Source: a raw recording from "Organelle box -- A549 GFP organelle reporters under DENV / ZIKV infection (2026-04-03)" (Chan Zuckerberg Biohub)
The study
Live A549 human lung adenocarcinoma cells, each well carrying one GFP-tagged organelle marker, were imaged in 3D on a spinning-disk confocal under four conditions: two uninfected replicate wells, Dengue virus and Zika virus.

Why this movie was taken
It is one of 14 uninfected control fields for this marker (wells A5 and B5; this one is B5), for comparison with 9 Dengue and 9 Zika fields. Nobody chose it for what it shows, so it may be uneventful. Two grey panels show the same field. Left: GFP-tagged GOLGA2, a Golgi apparatus marker, as a maximum projection that may not span the cells' whole depth, reduced in size, with gamma 0.7; the brightest parts can saturate. Right: label-free phase, one plane, reconstructed from brightfield. Scale 0.352 µm per pixel. There are only 4 frames, at 0, 6, 12 and 18 h after the first frame, so cells can move, divide or detach unseen between them. Contrast is fixed; bleaching, drift and focus are not corrected. No virus was added to this well. Fields of one well may overlap and are not independent replicates.

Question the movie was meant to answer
In uninfected cells, what do the GOLGA2 signal and the cells look like over 18 h, and what, if anything, changes?

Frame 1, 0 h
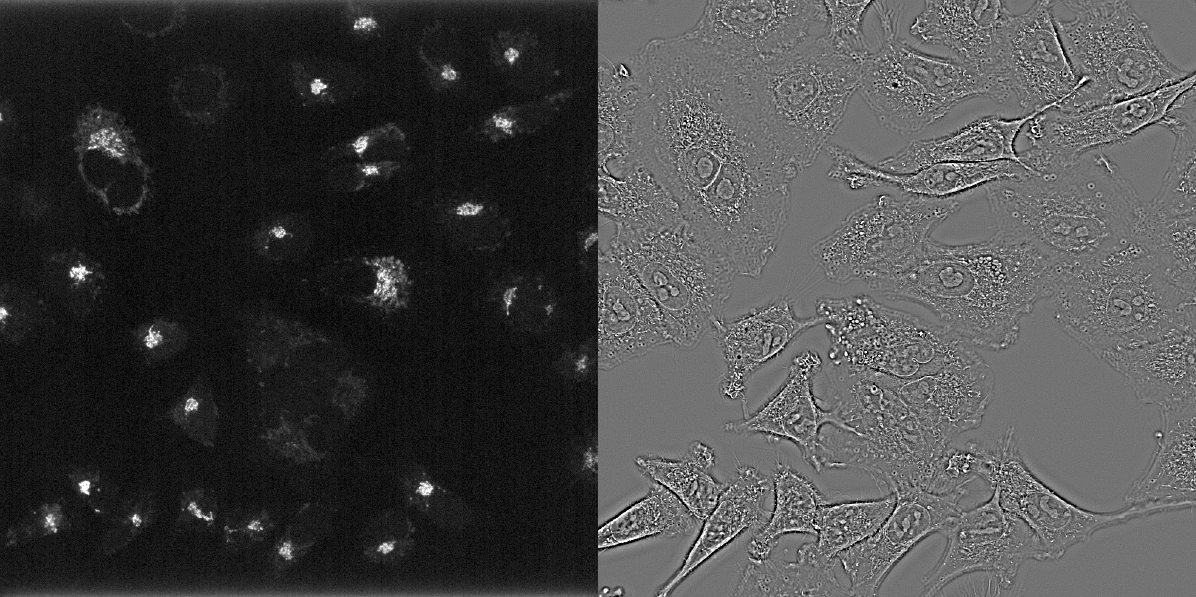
These are A549 lung carcinoma cells carrying GFP-tagged GOLGA2 (GM130), a matrix protein on the cytoplasmic face of the cis-Golgi, where cargo arrives from the ER. In other mammalian cells, GM130 helps tether incoming vesicles and link stacks into a ribbon, while dynein gathers the Golgi along microtubules near the centrosome; the ribbon is dismantled at mitosis and rebuilt in the daughters. Dengue and Zika replicate on ER membranes and mature through the Golgi, so these uninfected cells show how much Golgi shape varies without virus.

At 0 h the culture is mostly in interphase: cells are attached, spread or spindle-shaped, with open substrate between them, and none is clearly rounded for division. Most hold GOLGA2 in one compact cluster beside the nucleus, as expected of an intact ribbon. The variation is already wide. A very large cell, apparently binucleate, has a looser, reticular Golgi and weaker signal encircling its nuclei, and another large cell has a similarly broad Golgi. A few cells show only faint perinuclear or diffuse signal, probably from low reporter expression, though a dispersed Golgi is possible. The weak perinuclear signal could be mislocalised tag in the ER or autofluorescence. Dispersed-looking Golgi alone is therefore no proof of infection.

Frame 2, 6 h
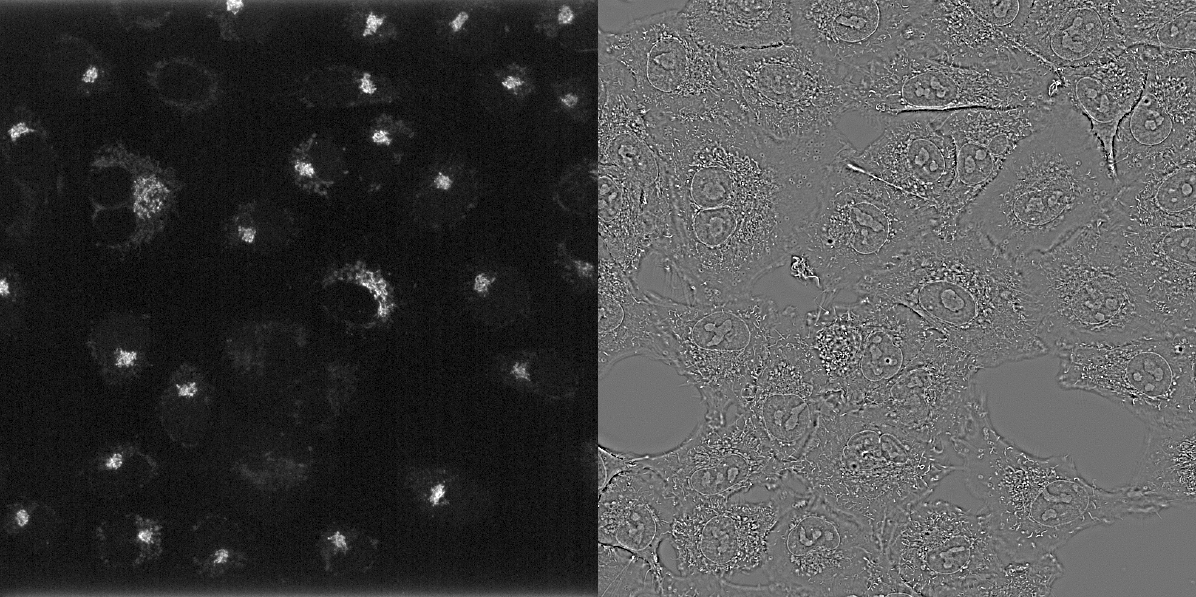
Over these 6 h the cells spread and rearranged while most kept an intact Golgi. Many of the narrow, spindle-shaped cells are gone. In their place are broader, flatter cells with clear round or oval nuclei, joined into a more continuous sheet around smooth-edged gaps. Probably they are extending their adhesions and contacts as the culture settles, though migration between frames makes many identities uncertain.

In most cells GOLGA2 is still one compact cluster beside the nucleus, so the changes in cell shape did not come with ribbon dispersal. The binucleate cell still has two nuclei, and its reticular Golgi now sits beside both rather than at one end, probably following a repositioned centrosome or rotation of the nuclei. The other large cell's Golgi now curves around its nucleus as a crescent. The faint group in the lower centre remains faint and without a compact cluster, which favours stably low reporter expression over a passing mitotic dispersal. No cell is clearly in mitosis, but unseen divisions are possible.

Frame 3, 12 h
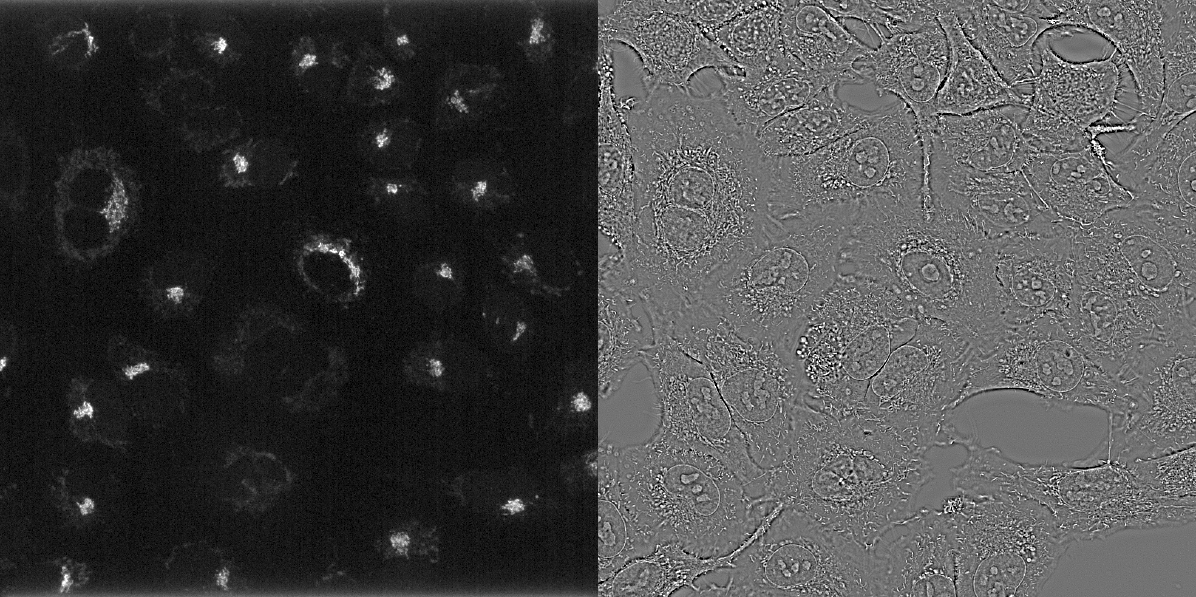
The cells keep closing up the sheet, open substrate falling from about 7% to 4% of the field, and at least one has probably divided unseen. Near the upper left, one weakly labelled cell with a faint perinuclear ring at 0 and 6 h is replaced by two, pressed together along a straight border. Their nuclei are about three-quarters the area of the earlier one, and each keeps only a faint ring, so low labelling seems to pass to daughters. A migrating neighbour is the alternative. No cell is clearly in mitosis at this moment.

Most cells still hold GOLGA2 in one juxtanuclear cluster; a few are elongated or branched, probably ribbons stretching as microtubules and cell shape change. The large mononucleate cell's crescent is thinner (about 5 µm at its widest, from 6.6) and reaches further round its nucleus, while its area and brightness barely change. Its membranes have therefore spread along the nuclear envelope rather than contracted.

The binucleate cell's Golgi has narrowed but still faces both nuclei. The large nucleolus that each nucleus showed at 6 h is no longer distinct, although nucleoli stay crisp in many neighbours; this may be an approach to mitosis, or a focus difference.

The lower-centre faint cells still lack a bright cluster. One of them carries larger refractile vesicles, perhaps endolysosomes, beside its nucleus, as it already did at 0 h, so vacuolation also occurs without virus.

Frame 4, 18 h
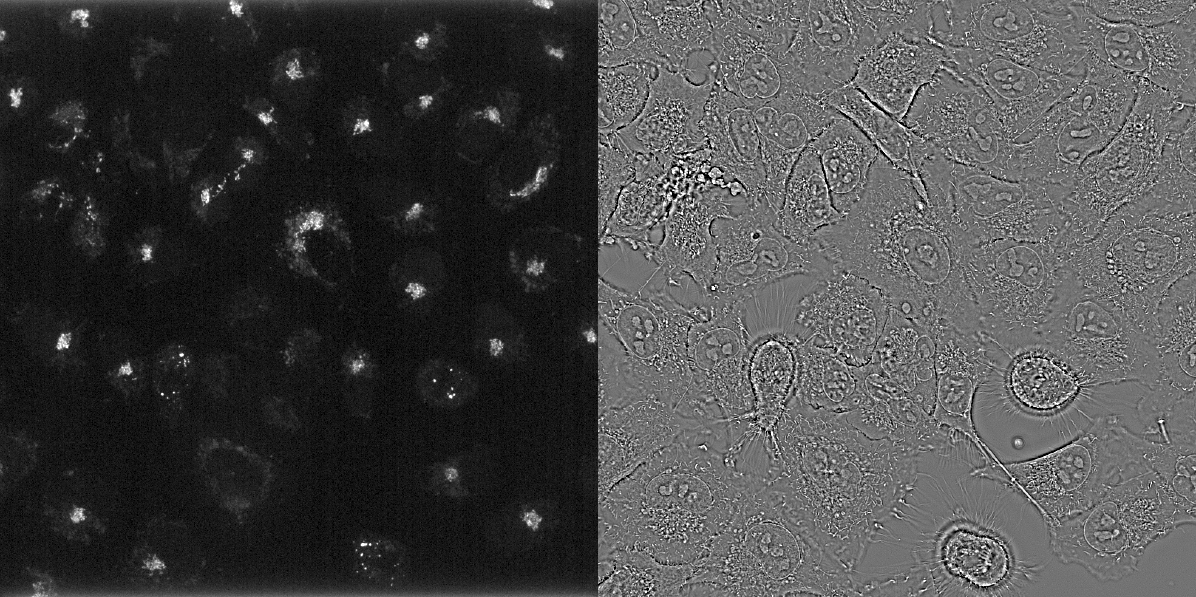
Several cells have now entered mitosis, and their Golgi ribbons have come apart. Three cells have rounded or partly rounded, leaving retraction fibres; in each, GOLGA2 is a few bright puncta over diffuse haze instead of a juxtanuclear cluster. In other mammalian cells, mitotic kinases including CDK1 phosphorylate GM130, releasing its partner p115 (PMC9263219), as the ribbon breaks into vesicles and remnants. Chromosomes are not clearly resolved, but the combination favours mitosis over death.

Other cells have probably just divided. Near the upper centre, two cells share a straight border, with compact clusters joined by a chain of puncta across it. Elsewhere, daughters rebuild a larger ribbon by the centrosome and a smaller one near the midbody that later fuse (PMC4679863), which could explain the chain. In the faint lower-centre group, at least four smaller nuclei lie where two larger ones were, still with little GOLGA2, so division is likely there too.

Flat interphase cells mostly keep one cluster. The large mononucleate cell's Golgi is again a broader, looser mass beside its nucleus, so its 12 h stretching was temporary. The binucleate cell is no longer recognisable. Three smaller cells in its area each carry GOLGA2 puncta over haze, with bleb-like refractile bodies between them. Multipolar division fits the earlier fading of its nucleoli, but death or displacement, with neighbours moving in, remains possible. Golgi scattering thus occurs here without added virus.

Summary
GOLGA2 (GM130) sits on the cis-Golgi, which interphase cells normally hold as one ribbon near the centrosome. At 0 h most cells have a compact juxtanuclear cluster, while a very large binucleate cell and one mononucleate cell carry broader Golgi and a few cells show only faint signal. From 0 to 12 h the cells flatten and open substrate falls from about 15% to 4% of the field, yet most clusters stay compact, so the ribbon tolerates changes in cell shape. The mononucleate cell's Golgi curves around its nucleus at 6 h, stretches into a longer, thinner crescent of unchanged area at 12 h, and is broad again at 18 h. The binucleate cell's Golgi lies beside both nuclei at 6 and 12 h.

Division probably began to show by 12 h, when one faint cell had become two. At 18 h three cells have rounded or partly rounded, with retraction fibres and GOLGA2 puncta over haze, as expected when mitosis dismantles the ribbon. A pair with compact clusters and puncta between them may be new daughters, and the faint lower group now has more, smaller nuclei. Where the binucleate cell was, three smaller cells hold fragmented GOLGA2.

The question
The movie answers this partly. All four frames clearly show that uninfected cells usually keep one compact juxtanuclear GOLGA2 cluster, with exceptions in the two broad-Golgi cells and the faintly labelled cells. Comparing 0, 6 and 12 h shows cell spreading without general Golgi dispersal. Only the 18 h frame shows convincing scattering, mainly in the rounded, probably mitotic cells, plus fragmented signal where the binucleate cell had been. Two other uninfected fields of this dataset also show scattered puncta in a rounded or dividing cell, so this is part of normal division. Vesicle-filled cells are present from 0 h, so neither scattered GOLGA2 nor vacuoles alone indicates infection. Six-hour gaps hide mitotic entry, reassembly and the binucleate cell's fate. One field cannot give reliable frequencies, and faint signal cannot separate low expression from dispersed Golgi.

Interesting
First, the binucleate cell may have divided abnormally. Its nucleoli had become indistinct at 12 h, and at 18 h three smaller cells with fragmented GOLGA2 occupy its area, which could mean multipolar division, known in other tetraploid cells (PMC3208627). Death or displacement with neighbours moving in is also possible. Confidence is low to moderate. Imaging every 5–10 minutes with DNA and centrosome markers would decide.

Second, Golgi architecture may scale with cell size or ploidy, since the binucleate cell has a looser, wider Golgi than its neighbours. The evidence is weak: the mononucleate cell with a similarly broad Golgi has a nucleus within the range of its neighbours, and flatter cells may simply spread their Golgi. Measuring Golgi volume against DNA content, and in cells made binucleate by blocking cytokinesis, would test this.

Third, the rounded cells keep discrete bright GOLGA2 puncta rather than only haze, as does the rounded cell in another control field. These could be Golgi remnants that seed daughter ribbons, or clumped tagged protein. I am confident of the puncta, not of their role. Endogenous GM130 staining, electron microscopy and tracking through division would separate these possibilities.

